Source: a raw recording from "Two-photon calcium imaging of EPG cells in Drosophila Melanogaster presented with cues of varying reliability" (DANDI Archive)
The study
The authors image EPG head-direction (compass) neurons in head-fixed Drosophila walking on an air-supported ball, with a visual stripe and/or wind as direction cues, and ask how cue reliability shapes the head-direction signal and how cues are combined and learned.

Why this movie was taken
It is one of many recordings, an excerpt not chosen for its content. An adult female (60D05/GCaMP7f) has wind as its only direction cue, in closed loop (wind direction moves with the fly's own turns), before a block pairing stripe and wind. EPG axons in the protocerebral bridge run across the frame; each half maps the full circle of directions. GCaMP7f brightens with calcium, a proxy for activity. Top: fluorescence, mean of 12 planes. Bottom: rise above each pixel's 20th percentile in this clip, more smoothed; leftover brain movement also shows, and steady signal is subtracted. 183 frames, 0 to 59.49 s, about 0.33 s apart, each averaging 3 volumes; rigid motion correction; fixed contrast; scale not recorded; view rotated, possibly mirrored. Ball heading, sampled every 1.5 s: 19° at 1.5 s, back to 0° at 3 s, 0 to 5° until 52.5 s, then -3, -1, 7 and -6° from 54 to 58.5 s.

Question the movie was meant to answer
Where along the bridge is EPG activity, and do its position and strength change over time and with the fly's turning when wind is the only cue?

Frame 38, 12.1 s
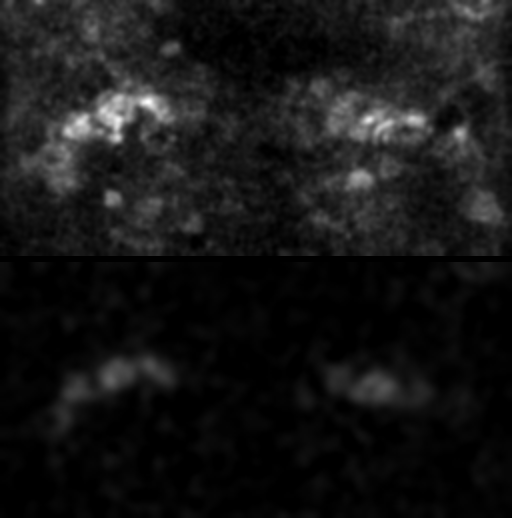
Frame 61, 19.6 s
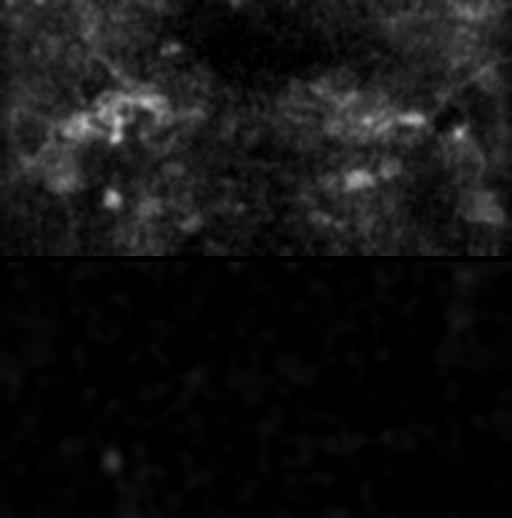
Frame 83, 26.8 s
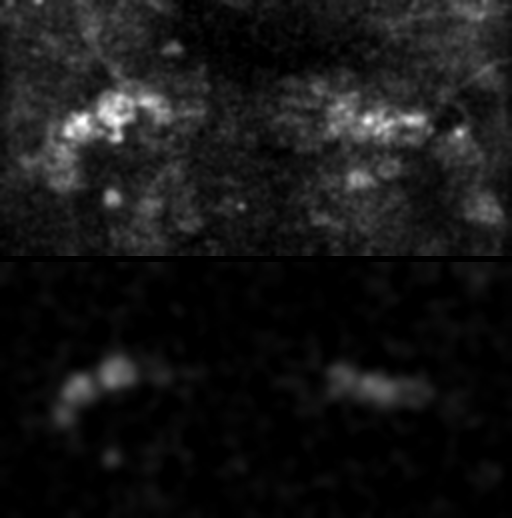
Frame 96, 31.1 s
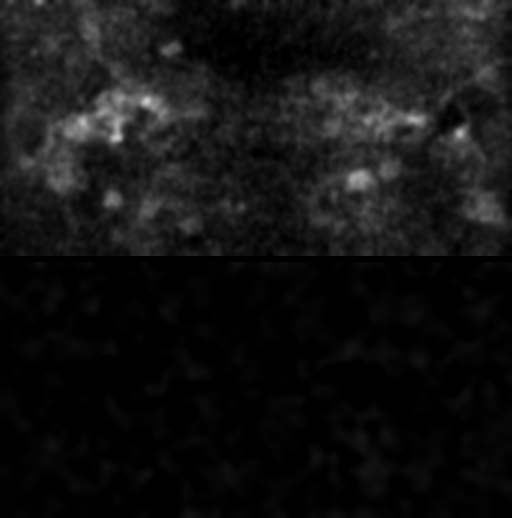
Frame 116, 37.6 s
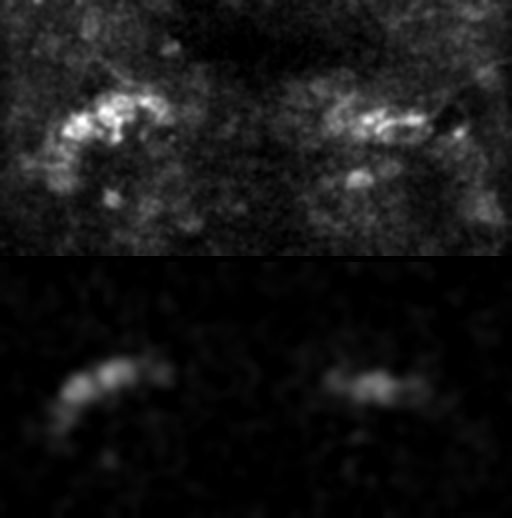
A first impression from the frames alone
Compass gain flickers on and off in both halves together while heading is constant. Seen: EPG signal relights and collapses repeatedly (for example lit at 12.1, 23.5, 26.8, 28.8, 34.0, 40.5 and 44.1 s; dark at 15.0, 25.5, 31.1, 35.6 and 41.2 s). Both halves switch together and peaks are graded, while sampled heading stays within 1 to 5°. Known: bump amplitude rises with turning speed, but turning is nearly absent here. Inference: a shared drive that does not depend on net turning sets ring gain in irregular bursts, often one to three seconds apart. It could come from arousal, small leg or body movements, forward walking, fluctuating wind input, or the ring sitting near its ignition threshold. Nearby cell bodies and fibres do not follow the flicker, which argues against focus change as the main cause.

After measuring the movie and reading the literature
Fly compass signal flickers while fly hardly turns
While a fly on a ball hardly turned for about 45 seconds, its compass neurons dimmed and brightened together in both halves of one brain structure, irregularly and at nearly the same place; the cause was not recorded, and small movements or changes in arousal are the likeliest guess.

EPG neurons hold the fly's heading as a bump of activity, copied in both halves of the protocerebral bridge. The question is whether its strength changes while the fly hardly turns, and why. The cause could not be tested: full-rate ball speed, fly video and a red marker are not available here, and two indirect motion tests were null.

The fluctuation is real in this recording. From 6 to 51 s both halves vary together (r 0.97), with a shared fast SD of 12.1% of mean brightness; none of 841 pairs of static patches exceeds 3.2%. It outlines the bridge and little else. Static tissue does correlate weakly in amplitude (1-2%), as scattered light would.

Could processing have made it? Averaging three volumes and 12 planes, smoothing and rigid correction would not produce a bridge-only change, but limit timing to about 0.33 s. Percentile subtraction does exaggerate the 'off' look: raw signal never disappears and brightness is unimodal. Heading sampled every 1.5 s can hide brief returns. The excerpt is the stretch with most turning of three random ones, from one block of one fly.

The change is mostly height. One component carries 92% of variance over eight hand-drawn boxes, with cosine 0.97 to the active profile; small shifts are not excluded. There is no preferred interval.

Net turning is an unlikely driver: from 34.5 to 51 s heading reads 4 degrees in 12 of 12 samples while brightness spans 179 to 304.

Across movies, the bridge exceeds every static patch pair in 5 of 8 still epochs: 3 of 3 in fly 36 (two clips), 1 of 3 in fly 34, 1 of 2 in fly 33. Strong flicker belongs to one of three testable flies; flies 40 and 41 were hardly ever still. Brightness follows heading change in three of the five other movies (Spearman 0.71-0.82), weakly in fly 41 (0.35), not in fly 40 (-0.15), and 0.31 (p = 0.052) in the main movie.

The nearest paper opened, PMC9729112, shows EPG bump amplitude correlating with rotational speed, largely through dopamine neurons; PMC5440168 shows amplitude varying with angular velocity. Left as new is fast fluctuation at near-zero heading change, strong in one fly. The source paper averages amplitude by cue and excludes immobility from accuracy; I found no description of this in the passages read.

My reading is unseen small movements or movement-linked arousal (about 60%, inferred). Intrinsic gain fluctuation remains possible (about 23%). Grooming alone is disfavoured by PMC10168698, where grooming activates only ventral areas.

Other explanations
(a) Intrinsic ring or neuromodulatory gain fluctuation without movement: fits the single gain component and the null motion tests; not separable here. About 23%. (b) Small out-and-back turns missed by 1.5 s sampling: 12 of 12 identical readings argue against frequent turning but not against brief returns. About 6%. (c) Fluctuating wind on the antennae: not recorded; wind is regulated by a mass flow controller at 0.2 m/s. About 6%. (d) Axial or in-plane motion: static patches reach at most 3.2% against 12.1%, masked shifts correlate at about 0.1, and nuisance traces predict 5% of variance cross-validated. A few percent is possible without a red marker. About 4%. (e) Laser or detector gain, repeated frames, shot noise: rejected by steady tissue, no identical frames and left-right agreement. About 1%.

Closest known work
Nearest opened: PMC9729112 (passages): EPG bump amplitude correlates with rotational speed, as earlier reports found; silencing ExR2 dopamine neurons almost abolishes this, and ExR2 activation transiently raises amplitude. Same: bump gain varies with a shared, behaviour-linked drive. Differs: graded with turning speed. Left as new: graded fast fluctuation within near-zero heading change, strong in one fly. PMC5440168 (opened, passages): EPG bump amplitude but not half-width varies with angular velocity; normalised to the 0-30 deg/s bin; nothing on rest in the passages read. PMC10168698 (opened, passages): brain-wide activity rises with walking, less consistently with flailing, only locally with grooming, which weakens grooming as a cause. PMC11584021 (opened, passages): EPG neurons in a sleep circuit; no such flicker in the passages read. PMC10881397 (opened, passages): PFL2 bump amplitude varies with rotational and forward speed; other cells. PMC12321575 (source, opened): condition averages. PMC13724273 (abstract only): slow waves with interhemispheric competition in dFBN cells. PMC4704792 and PMC6320684, tried by id for Seelig and Jayaraman 2015 and Green 2017, could not be opened, so standing-fly observations there are unchecked.

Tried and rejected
Repeated frames: none. Rigid motion: masked shift SD 0.04-0.07 px, r about 0.1. Nuisance regression: cross-validated R2 0.05. Rhythm: none beyond AR(1). Two-state switching: not preferred. 1 deg heading changes as trigger: no. Part of a check crashed on an array shape; the mixture and spread statistics were rerun in a check, the right-to-left regression was not. Over the whole clip, static regions do correlate with the bridge (background r 0.56-0.75, fibre 0.65) and the left soma opposes it (-0.58), because regional brightness changes by roughly 5-15% in the moving episodes; within the flicker these fall to 0.09-0.24 for background, 0.18 for the fibre and -0.09 for the soma. So the large moving episodes are less clean than the flicker.

